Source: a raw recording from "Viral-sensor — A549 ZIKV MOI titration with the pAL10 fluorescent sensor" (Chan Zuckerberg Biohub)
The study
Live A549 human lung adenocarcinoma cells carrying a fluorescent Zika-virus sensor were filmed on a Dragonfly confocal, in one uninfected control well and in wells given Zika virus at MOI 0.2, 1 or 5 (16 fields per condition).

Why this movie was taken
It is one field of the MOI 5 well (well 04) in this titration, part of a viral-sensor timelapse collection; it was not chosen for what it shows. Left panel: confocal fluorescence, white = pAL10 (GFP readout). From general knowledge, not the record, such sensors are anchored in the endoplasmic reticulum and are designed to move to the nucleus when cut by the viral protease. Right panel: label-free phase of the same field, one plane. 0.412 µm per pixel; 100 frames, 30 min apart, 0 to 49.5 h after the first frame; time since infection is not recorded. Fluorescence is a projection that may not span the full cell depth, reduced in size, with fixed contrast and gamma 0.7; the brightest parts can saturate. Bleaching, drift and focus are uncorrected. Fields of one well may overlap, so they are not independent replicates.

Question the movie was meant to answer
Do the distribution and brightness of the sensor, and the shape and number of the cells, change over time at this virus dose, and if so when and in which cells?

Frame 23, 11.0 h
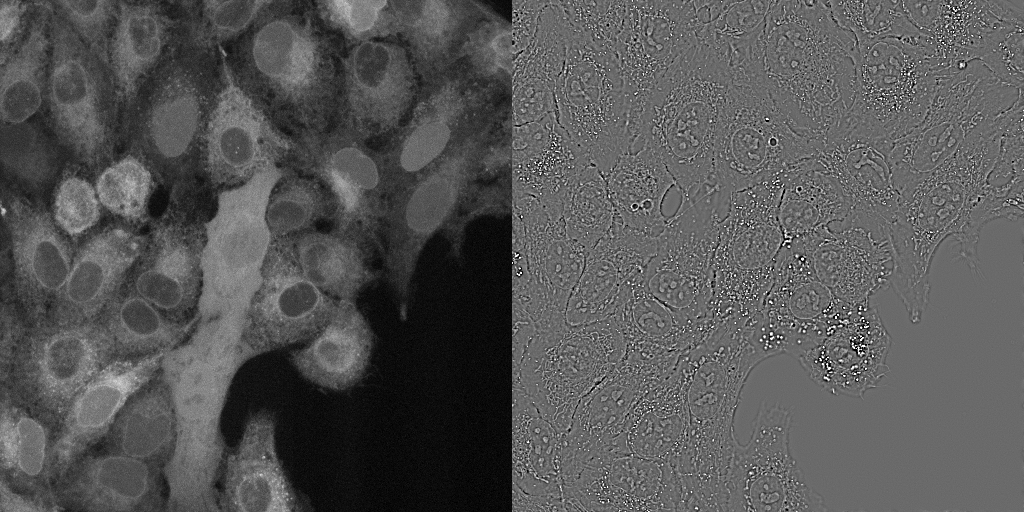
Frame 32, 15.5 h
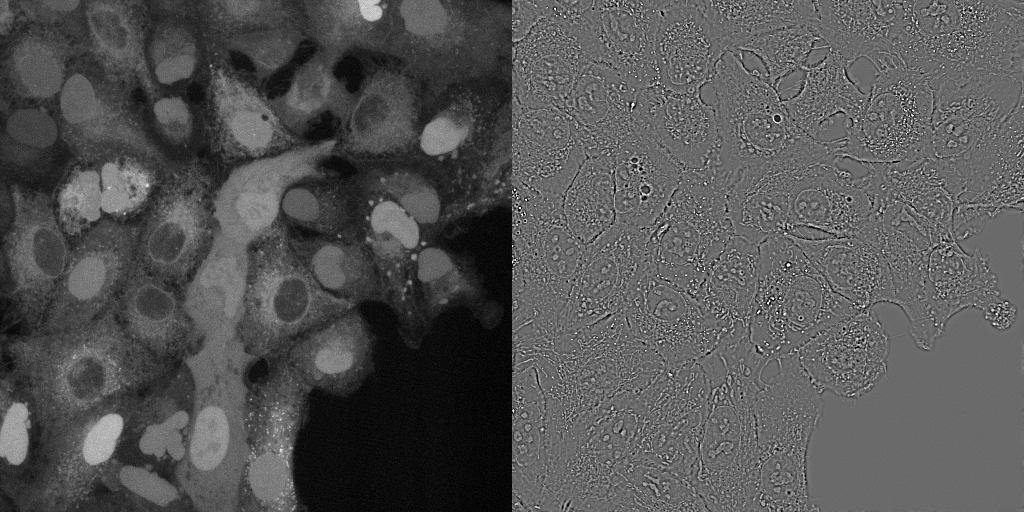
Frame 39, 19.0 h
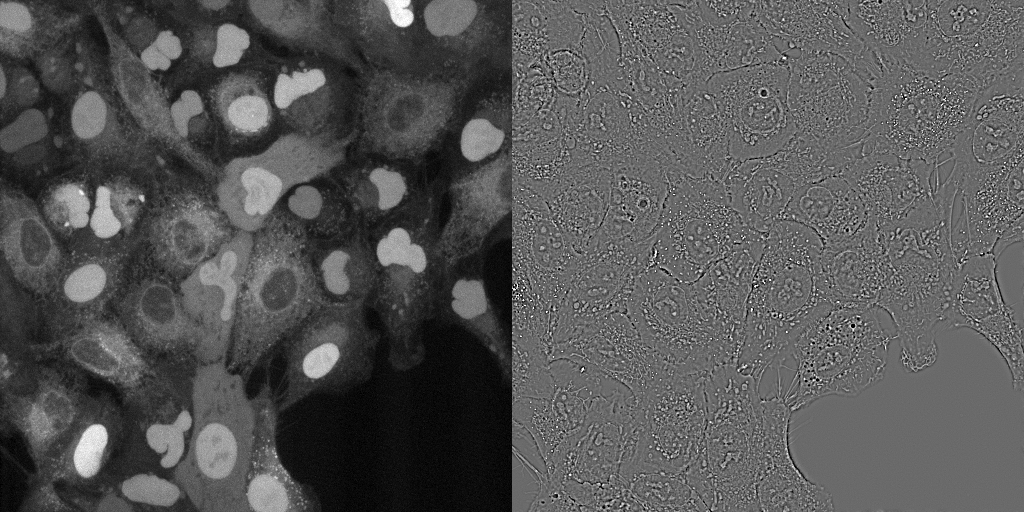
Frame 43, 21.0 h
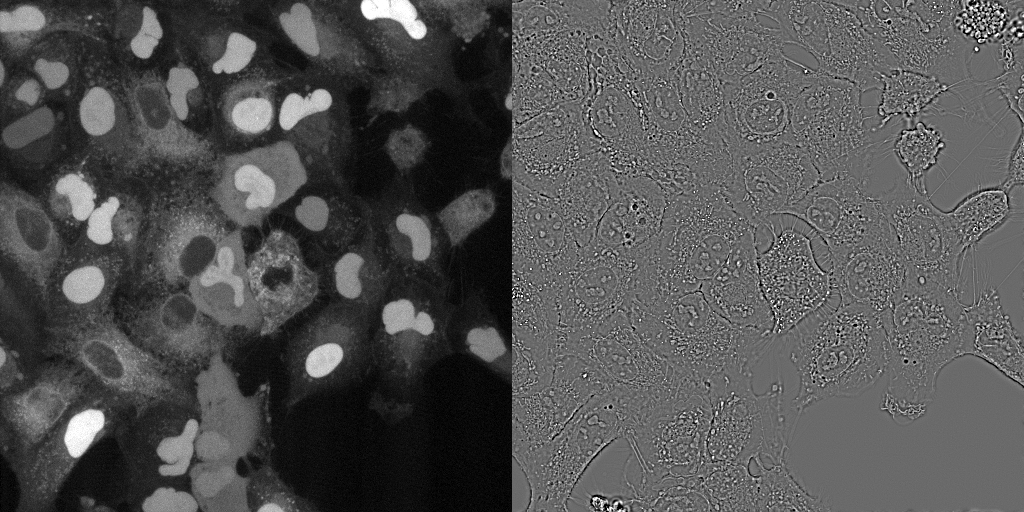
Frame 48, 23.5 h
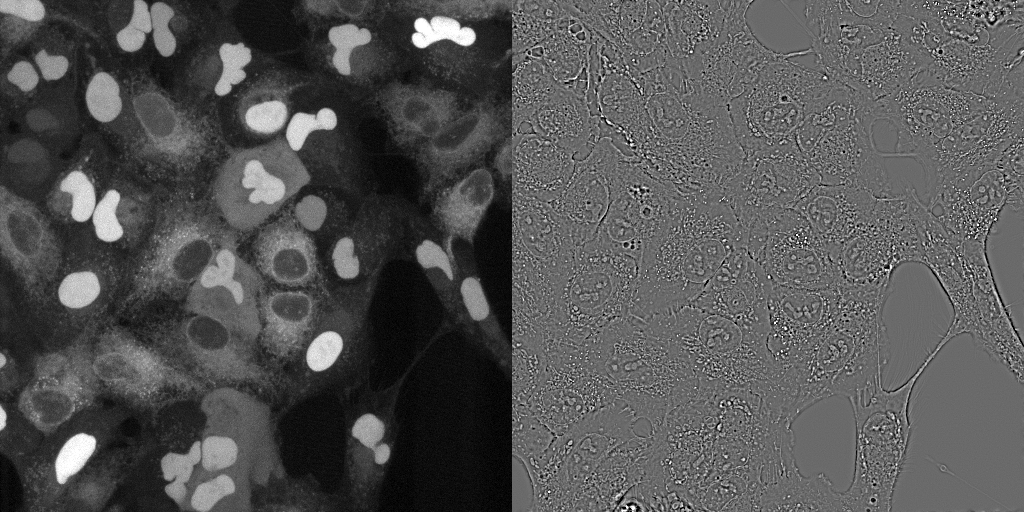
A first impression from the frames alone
Two sister cells release the sensor at least 24 h apart. Seen: a rounded cell at 5.5 h gives two touching nuclei by 7.0 h. Both are dim and rimmed to about 11 h. One fills with GFP by 12.5-14.0 h. Followed across the contact sheets, the other appears to be the left-edge cell that stays ER-patterned to about 36.5 h, divides at 37 h and shows release only in its daughters (38.5-39.5 h). Two other likely sister pairs (mitoses at about 4.5 h and 10-10.5 h) convert together, so sisters can agree. Inference: sisters share the mother's sensor expression, genotype and virus exposure. A gap this long points to unequal inheritance of early viral genomes or replication sites at division, infection after division, or diverging innate responses. The notes mention neighbours differing in timing, but never sisters.

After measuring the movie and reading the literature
Two Zika-exposed sister cells respond a day apart
Two cells born from one division in a Zika-treated culture switched on a virus-protease sensor about 24 hours apart; this was one of 2 split pairs among 15 sister pairs scored, and 10 of the 15 switched within an hour of each other by eye.

First, what could not be shown. No viral RNA, dsRNA or viral protein was imaged and the time of infection is unknown, so no cause of the gap is tested. I did not compare sisters with equally close non-sisters, the test most needed for any claim about inheritance.

What is seen is clear. A cell rounds up at 5.5 h (frame 12), and its daughters L and R can be followed to frame 73. They start alike: nuclear level 0.18 and nucleus/surround ratio about 0.7 in both. R passes a ratio of 1.35 at 14.5 h and later exceeds 9. L stays dark and rimmed until it divides at 36.5-37 h; its daughters then fill and reach 8-9. The gap is about 24 h. L's ratio does rise at frames 65-71 at the image edge, but its absolute nuclear level does not. A projection that misses some depth cannot keep one nucleus dark for over 50 frames beside a bright sister.

A second pair, in another field of the same well, is split by at least 15 h. In total 2 of 15 scored MOI 5 pairs, from three fields of one well, are split; shuffling partners gives 3.4 (p = 0.28). Splits are thus no commoner than chance. One dropped pair might have been a third.

Among the 12 pairs in which both cells release, 10 agree within 1 h by eye, with a mean difference of 0.8 h against 2.7 h after shuffling (p about 0.0002). This was unblinded. Automatic times for the same pairs are looser, with a median of 1.75 h and a mean of 2.0 h, partly from tracking failures. Synchrony is a lead, not a result.

The most economical reading is that one daughter was productively infected early and the other was not. R released under 9 h after birth, close to the 8 h onset published for a similar dengue reporter, which suggests infection before or near the division. A single genome passing to R, late infection of L, and a stalled infection in L all remain open. Few new bright nuclei appear after about 20 h, which weighs against strong secondary spread, although those counts also lose cells.

No paper accompanies the record. The nearest opened paper already notes sister differences in antiviral response; heritable susceptibility is known in A549 for adenovirus. What is left as new is a timed example with a flavivirus protease sensor. Ten searches of open papers found no such lineage analysis.

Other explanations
1) Unequal inheritance of the only productive genome or site (about 35%). For: R's short lag after birth. Against: no viral RNA imaged; most sisters agree. Needed test, not possible here: viral RNA or dsRNA stain in split sisters.
2) Infection of each sister after division, L late from progeny (about 30%). For: 38 h leaves time. Against: few new bright nuclei after f40; no rise at MOI 1 after f50. Needed: entry block after inoculation.
3) Both infected, L stalled by chance or innate defence (about 25%). For: such heterogeneity is published. Against: no marker here.
4) Release triggered by L's own division (about 5-10%). For: ratio already 1.7 at f77, straight after mitosis. Against: the births of L/R and P2 leave dark nuclei, and L's daughters keep rising for 11 h. Divisions in the uninfected movie were not tracked.
5) Tracking error (below 3%): continuous frames.
6) Different sensor level: L and R start equal (0.177/0.70, 0.178/0.72).

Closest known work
PMC10627821 (opened, passages): nearest. EMCV replication heterogeneity shapes antiviral response; states that antiviral-response heterogeneity has been reported between sister cells. Left as new: the same kind of split in a flavivirus protease readout, with time gaps.
PMC9640912 (opened, passages): ER-anchored NS2B3-cleaved nuclear reporter in DENV-infected U2OS, onset about 8 h, half-maximum about 14 h. Same readout; no sister analysis in the passages returned.
PMC11542551 (opened, passages): A549 adenovirus susceptibility follows a cell state kept over 9 weeks. Relatives share outcome; clonal populations, not filmed sisters.
PMC8402812 (abstract opening only): review of infection variability.
PMC6418128 (abstract opening only): sisters' transcription correlates, no virus.

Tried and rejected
Not run: distance-matched non-sister comparison, blinded scoring, permutation on automatic times, tracking of divisions in the uninfected movie. Automatic tracking drifted off several nuclei (P1L, P2a, P5a, Q2b, Q3a, T2), so L was re-measured on hand anchors and pair times were read by eye at about 1 h resolution. Dropped: P6 (sister leaves the field; the one kept is late, about f50, so it may have been a third split), P7, T2, U2 (lost), U1 (one sister lost for part of its track), Q8 (both late, checked alongside the test and not added). Births of T1, T3 and Q9-Q11 rest on neighbouring sampled frames; P2's on frames 9-11. Touching sisters share a neighbourhood and can bleed light into each other. Bright-nucleus counts miss lobed and edge nuclei; they fall late in the movies through loss of cells or shape change, so a plateau could hide some new conversions. An earlier draft gave 6 of 30 unreleased cells; the list used gives 4 of 30.

